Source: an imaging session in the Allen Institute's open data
# A resting visual cortex beats at 3.4 Hz when it has something to look at

This mouse was meant to learn that a change on a screen brings water. It hardly licked. It ran for minutes, sat still for minutes, and ran again, and its visual cortex handled the same pictures very differently in the two states. At rest, with stripes on the screen, thousands of neurons fell into bouts of a shared rhythm of 3.4 beats per second. Rest in front of a blank screen produced almost no such bouts. On average, the beat appeared first at the depth where visual signals also appeared first.

The long viewing times exposed a second, slower process. About a fifth of the neurons responded weakly when the screen switched to their preferred picture, then grew more active for five seconds while it stayed.

## The circuit and the experiment

Primary visual cortex receives the eye's signals through the thalamus. They arrive mainly in layer 4 and spread to layers 2 and 3 above and layer 5 below. Its neurons prefer edges of particular orientations, and their responses depend on whether the animal is alert and moving. That much is established.

Here one adult female mouse expressed a fast calcium indicator, jGCaMP8s, concentrated in the cell bodies of excitatory and inhibitory neurons alike. The recording followed 3,490 neurons in a column 400 µm wide, at eight depths from 39 to 308 µm, about eleven times a second. Activity is given as the percentage by which a cell's fluorescence exceeds its baseline.

The session belongs to the first stage of training in a change-detection task. Five minutes of grey screen were followed by thirty of striped gratings, five more of grey, and ten repeats of a short film. The grating switched by 90° every 6 to 12 seconds, 243 times, with no blank between. There were four gratings: two orientations, each with a twin rotated by 180°. They are taken to be stationary, as is standard at this stage, so twins should differ only in where their light and dark bars fall.

A free drop of water followed each switch by 0.14 s, but the sensor registered only ten licks in the whole session. The mouse did notice something: when running, it briefly slowed by about 5 cm/s after a switch. Unless the sensor missed its licks, it showed no sign of having learned the task. Its cortex was highly visual. Of all cells, 72% distinguished at least one grating from its twin, and 91% responded repeatably to the film.

## The rhythm comes with rest and a picture

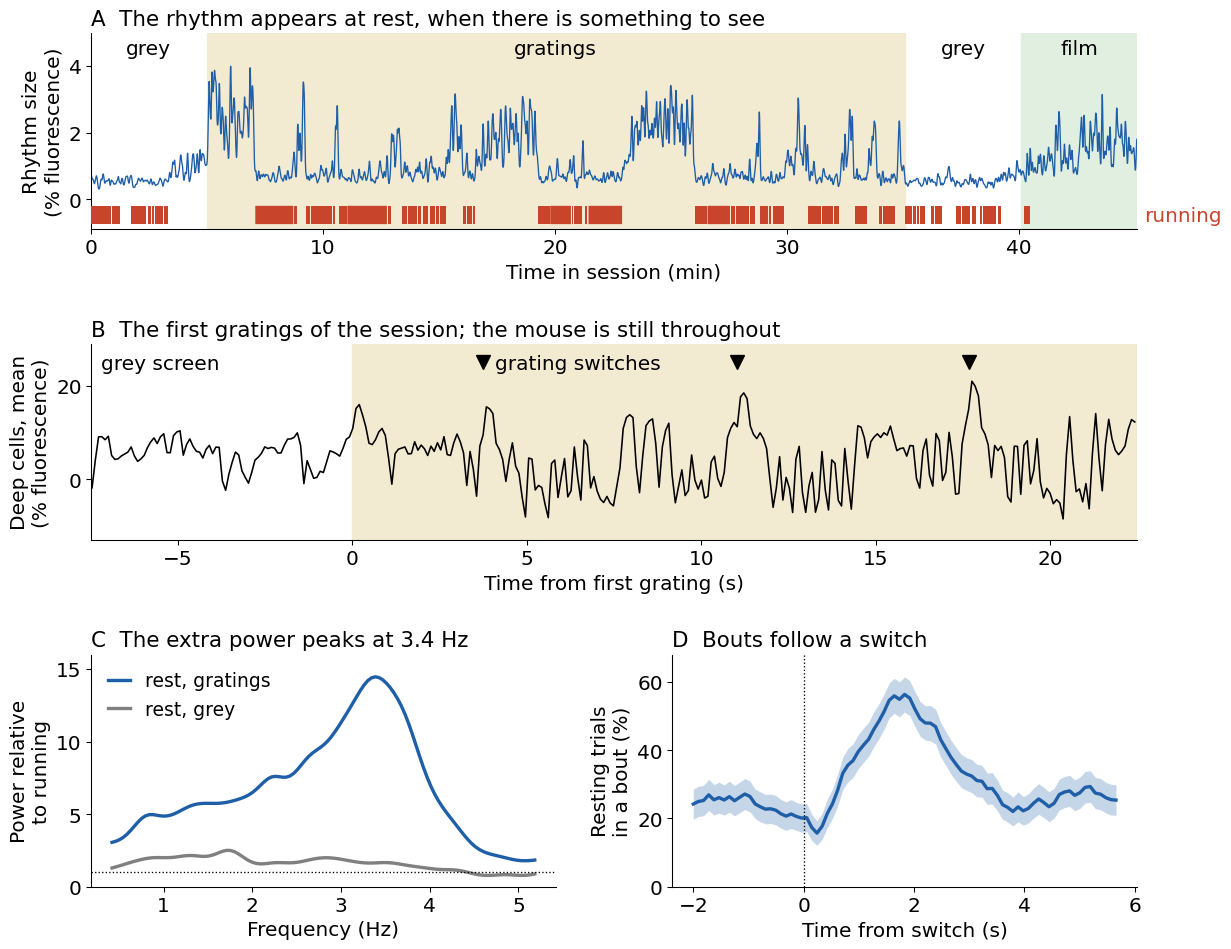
During the gratings the population produced 130 bouts of rhythm, meaning stretches of about a second or more in which the 2.5 to 4.5 Hz fluctuation of the two deepest cell populations exceeded nearly anything seen during running. A typical bout lasted 1.7 s, or five to six beats, and the longest lasted about 4 s. Bouts filled 32% of resting time. Power in this band was ten times higher at rest than during running.

Rest alone did little. Four minutes of rest facing the grey screen brought irregular dips in activity but almost no bouts, and less than a sixth of the power seen at rest with gratings. The clearest test came by luck, because the mouse was already sitting still when the gratings began (panel B). Bouts filled practically none of the last minute of grey and 54% of the first minute of gratings. Slower bouts, near 2.8 Hz and partly tied to the scenes, filled 20% of resting time during the film. No water was given then, so the rhythm probably does not require the water or the sound of its valve.

Three things made a bout more likely. One was longer rest: bouts filled 16% of the first 20 seconds after the mouse stopped, and 45% of the time beyond 80 seconds, though only three rests lasted that long. Another was a recent switch, with its drop of water. This raised the chance of being in a bout from 24% to 51% between 1.2 and 2.4 s later, although the individual beats were not timed to the switch. The third was the picture itself. One orientation yielded bouts 42% of the time and the other 25%.

Nine cells in ten followed the beat, and of those 3,156 cells only three ran in opposite phase. That argues against tissue movement from breathing, which should brighten some cells and dim others. Cells also beat about 1.6 times more strongly when their preferred grating was showing. The surrounding mesh of fibres carried the rhythm too, so nine in ten may be an overestimate, but about half the cell-body signal remained when that surround was fully subtracted, and three cells in four still followed the beat.

Electrical recordings in other mice have found visually evoked 3 to 5 Hz oscillations that reduce cortical responsiveness (Einstein and colleagues, 2017), and have tied this rhythm to the loop between thalamus and cortex (Nestvogel and McCormick, 2022), though its origin is debated. This is probably the same phenomenon. Arousal was not measured here, but a plausible mechanism is that falling arousal leaves the loop prone to oscillate, and visual input supplies the push. The push is not always needed, since other mice show occasional bouts before a blank screen (White and colleagues, 2026).

Two further details differ from earlier reports. Einstein's oscillations were similarly likely at high and low arousal, whereas these depended steeply on rest. And a related 5 Hz rhythm grows over days as a stimulus becomes familiar (Gao and colleagues, 2021), whereas this one was strong within seconds of the session's first grating and became less common later. Whether this mouse had seen gratings on earlier days is unknown.

## One depth leads both vision and the beat

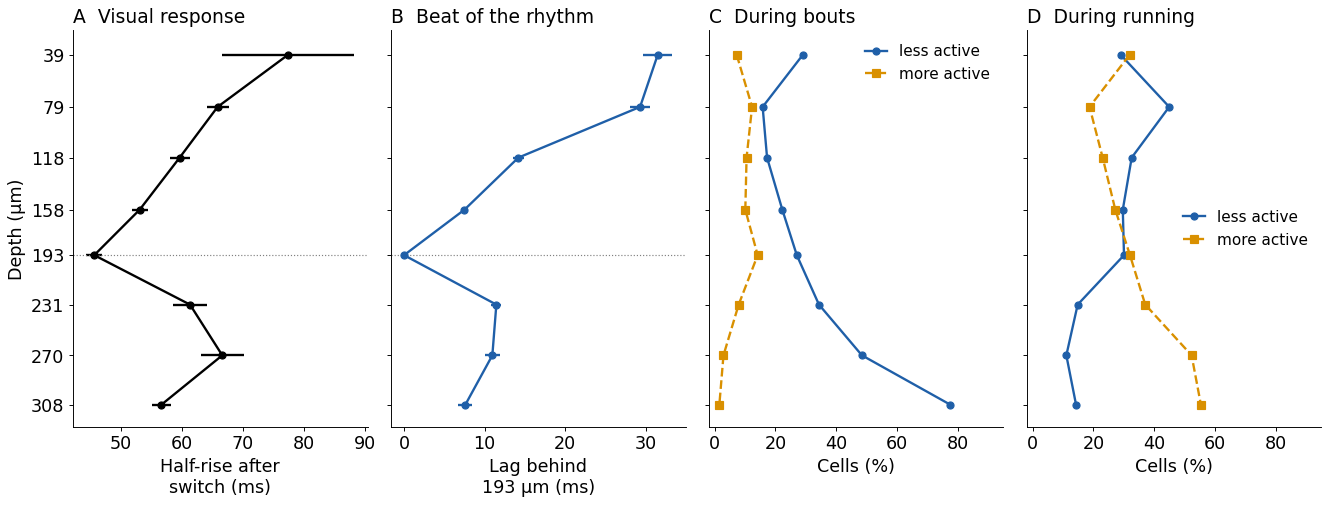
Switches fell at varying moments relative to the microscope's scan, so average timing can be resolved far more finely than a single frame. Cells at 193 µm responded first, reaching half their response 46 ms after a switch (panel A). Above them the delay grew steadily: 53 ms at 158 µm, 60 ms at 118 µm and 66 ms at 79 µm. The three deeper populations took 57 to 67 ms.

The rhythm followed nearly the same order (panel B). On average, the beat came first at 193 µm. It appeared about 8 ms later at 158 µm, 14 ms later at 118 µm and 29 ms later at 79 µm, and 8 to 12 ms later in the cells below. The populations at 158 and 193 µm were scanned simultaneously, and the deeper one led in 92% of bouts, so the scanning order cannot explain its lead.

The simplest reading is that the beat enters by the same route as a visual signal, as it would if the thalamus delivered it. The leading depth is surprisingly shallow, since 193 µm would normally be assigned to layer 2/3. Cell bodies were about 10 µm across from 118 to 231 µm, so size does not single out that depth, but they widened to 13 µm at 308 µm, as expected on entering layer 5. A reasonable guess is that this cortex is thin or compressed, or that the stated depths are too small, and that the leading cells lie in or near layer 4. No anatomy confirms this. Cell types that differ in how fast their calcium rises could also produce the same ordering in both measurements.

## Bouts quieten deep cells but leave the picture readable

The rhythm was a state of reduced activity. Compared with other resting moments, matched for grating and time since the switch, mean activity during bouts fell from 5.7% to 3.8%. A third of all cells were reliably less active and 9% were more active. The loss grew sharply with depth: 16% of cells were suppressed at 79 µm, 48% at 270 µm and 78% at 308 µm (panel C above). Only the 69 cells at 39 µm broke the trend, with about 30% suppressed. Deep cells probably fire fairly steadily between bouts, so a rhythm made of repeated pauses costs them most.

The visual message shrank but survived. In cells with a sustained preference, the preferred grating added 26 percentage points of activity during running, 14 during ordinary rest and 10 during bouts. Even so, a single frame of population activity identified which of the four gratings was showing on 90% of occasions within bouts, against 94% in ordinary rest and 98% during running. The troughs of the beat were about as informative as its peaks. Calcium outlasts spikes and may bridge brief silences, but the rhythm clearly does not erase the picture from one cycle to the next.

Shared fluctuations at rest spanned the whole field. Cells 15 to 30 µm apart had a correlation of 0.065, and cells 200 to 400 µm apart still had 0.046. During running these values were 0.029 and 0.013. The surrounding fibres may supply about a third of each value. Preferences, in contrast, were almost fully intermingled: close neighbours favoured the same grating in 27.5% of pairs, against 26% by chance. Rest thus imposes common timing on cells that carry different messages.

## Running lowers activity near the surface and raises it deep down

Running is well known to strengthen visual responses, and here it roughly doubled the grating-specific signal, by a factor of about 1.5 at 79 µm and 2.3 in the deepest cells. Its effect on overall activity, however, reversed across the column (panel D above). At 79 µm, 45% of cells were less active during running and 19% more active. At 308 µm, 14% were less active and 55% more active. The few cells at 39 µm were evenly split, although their mean activity fell.

Running can shift the tissue and alter blood volume, which changes baseline brightness. But the reversal also held for brief calcium transients, which fell by 36% at 79 µm and rose by 41% at 308 µm. Part of the deep increase simply reflects escape from the rhythm. With bouts excluded, the share of the deepest cells that running excited dropped from 55% to about 40%.

The picture mattered as well. On the grey screen, running lowered mean activity at every depth down to 231 µm. Other work shows that running recruits several classes of inhibitory neuron, in a way that depends on visual context (Pakan and colleagues, 2016). A likely account is that running adds both excitation and inhibition, and that near the surface inhibition wins in all but the well-driven cells.

## A fifth of the cells build up their response after a switch

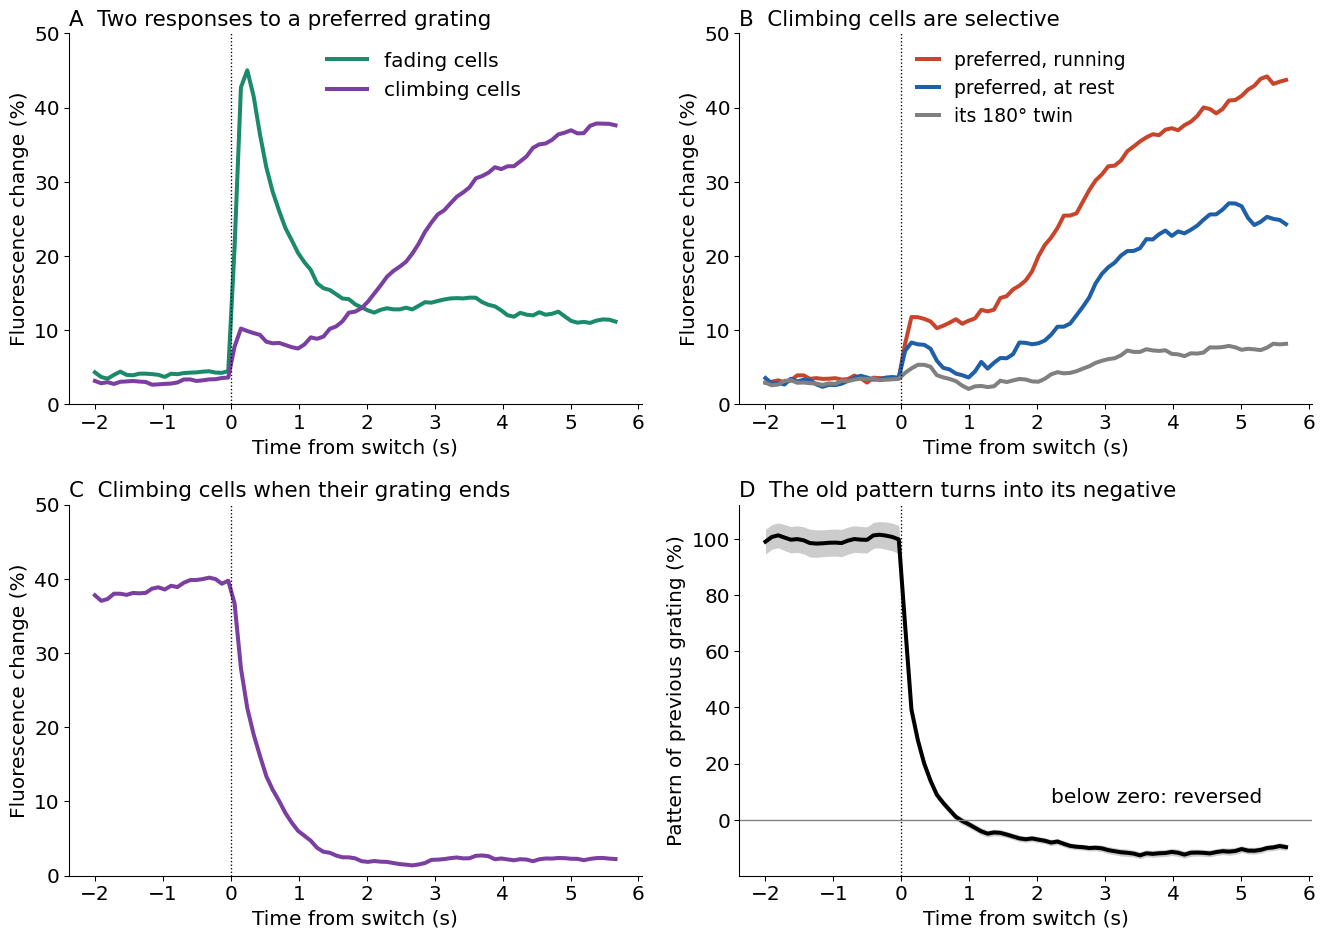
The population average suggests that little happens after a switch. Activity jumped from 7% to 13%, sagged below 5% between one and two seconds, and returned to 7%. Beneath that return, different cells had taken over.

Fading cells, 26% of the population, gave a prompt response to their preferred grating and then declined. Climbing cells, 19%, were more active after five seconds than at the start. The two groups are ends of a continuum. In the clearest members, measured on trials not used to pick them, fading cells averaged 40% in the first half second and 12% at five seconds. Climbing cells sat near 10% early on, reached half their rise at 2.7 s, and arrived at 37% by five seconds. They made up about 15% of cells in the upper five populations and 26% in the lower three.

The climb was specific. The twin of the preferred grating brought these cells to only 8%, and the other orientation left them at baseline. It was not a slow accumulation in the indicator, because the signal halved within 0.3 s once the grating was replaced (panel C). The surrounding fibres showed less than a tenth of the rise. It occurred during running, when there was no rhythm, and on 46 of 48 trials in which the mouse stayed completely still. Anticipation of water is an unlikely cause: all four gratings predicted water equally, and the climb was present after the very first switch.

Yet these cells need not be slow. The session's opening grating was the only one that followed grey and brought no water, and it produced no climb. The climbing cells that preferred it averaged 23% in the first second, close to the level they usually took five seconds to reach at rest. After 27 resting switches to the same grating, that first second averaged 7% and never exceeded 14%. This is a single trial, but it suggests that the climb is a recovery from suppression brought on by the previous grating or by the drop.

Mouse visual cortex is known to contain cells whose responses grow during stimulation alongside cells whose responses decline. Which a cell does reflects the balance of input from two inhibitory classes, parvalbumin and somatostatin neurons (Heintz and colleagues, 2022). Slowly waning inhibition could likewise uncover a steady input here. What starts that inhibition is uncertain, since every switch came with a drop of water, and eye movements were not tracked. Whatever the cause, a switch and the scene that lasts after it are carried most strongly by different neurons.

## The previous grating leaves a negative trace

Each grating could be preceded by either twin of the other orientation, and the population retained which one it had been. The pattern that distinguished the previous grating from its twin collapsed after the switch, crossed zero at 0.9 s, and then reversed (panel D above). From 3.5 to 5.7 s it stood at minus 11% of its former strength, with little sign of recovery. It was reversed on 80% of trials. Uncorrected fluorescence showed nearly the same reversal, and the grating yet to come, which the cortex could not know, left no such trace.

For individual cells the effect was small. They idled at 2.0% after their preferred grating, compared with 3.2% after its twin. If the preferred grating then returned, the early response reached a level about 9% lower than otherwise. That shortfall matched the lowered starting level, so the memory behaves more like a subtraction than a loss of sensitivity.

This resembles a negative afterimage. Recently active neurons may be held down by slow potassium currents, or the adaptation may be inherited from the retina and thalamus. The session cannot distinguish these. It does show that a population whose response holds up for seconds can still carry a cost of that activity into the next scene.

## A few cells prefer what quietens the rest

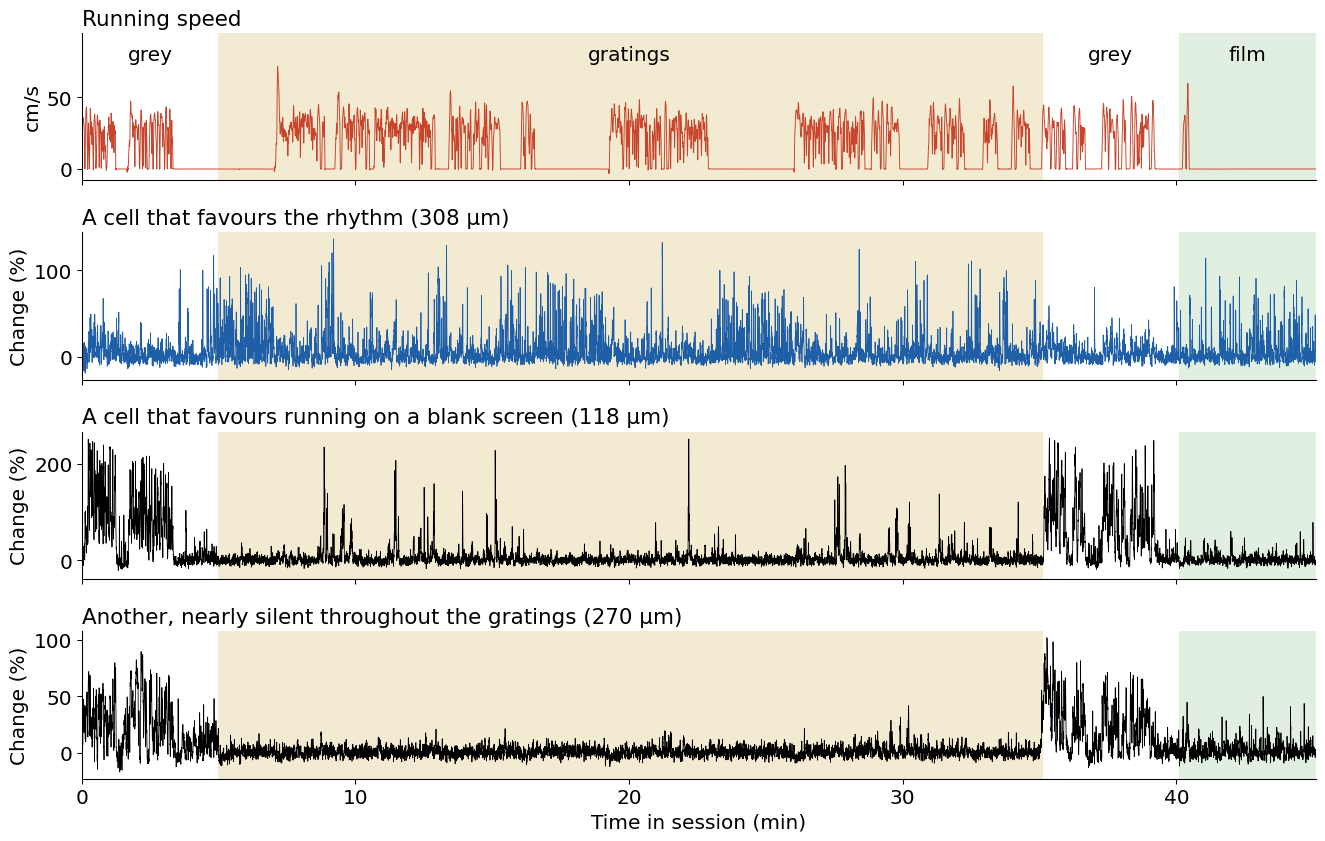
The minority that became more active during bouts was a stable group. The 5% of cells most enhanced in the earlier bouts were about 1.7 times as active in the later bouts as in other rest. One of the most striking lay at 308 µm, where only about one cell in seventy was enhanced. It averaged 30% during bouts, 8% during other rest and under 5% during running. Such cells might fire on the rebound from each pause, or be released when their inhibitory neighbours fall silent.

Another rare group was most active when the mouse ran with nothing to see. Nineteen cells, about 0.5%, averaged over 20% while running on grey, at least three times their activity while either running with gratings or resting on grey. They did this in both grey periods, half an hour apart; about twice as many qualified in each period taken alone. Their median activity in those three conditions was 36%, 6% and 3%. One cell at 118 µm averaged over 100% when running on grey and 8% when running with gratings.

These cells were scattered from 79 to 308 µm. Their behaviour recalls the inhibitory neurons that express the peptide VIP, which follow locomotion and are suppressed by high contrast (Millman and colleagues, 2020). That identity is a guess, since the indicator does not reveal cell type.

## What the session adds

These are observations of one column in one mouse, and the mechanisms are inferred. They show that before any sign of task learning, the response to a grating already depends on how long the animal has rested, how long the grating has been present, and which grating came before. A rhythm after each switch and a ramp towards the next reward could both be mistaken for products of training. This cortex produced both in the first minute of gratings, before the sensor had registered a single lick at a drop.

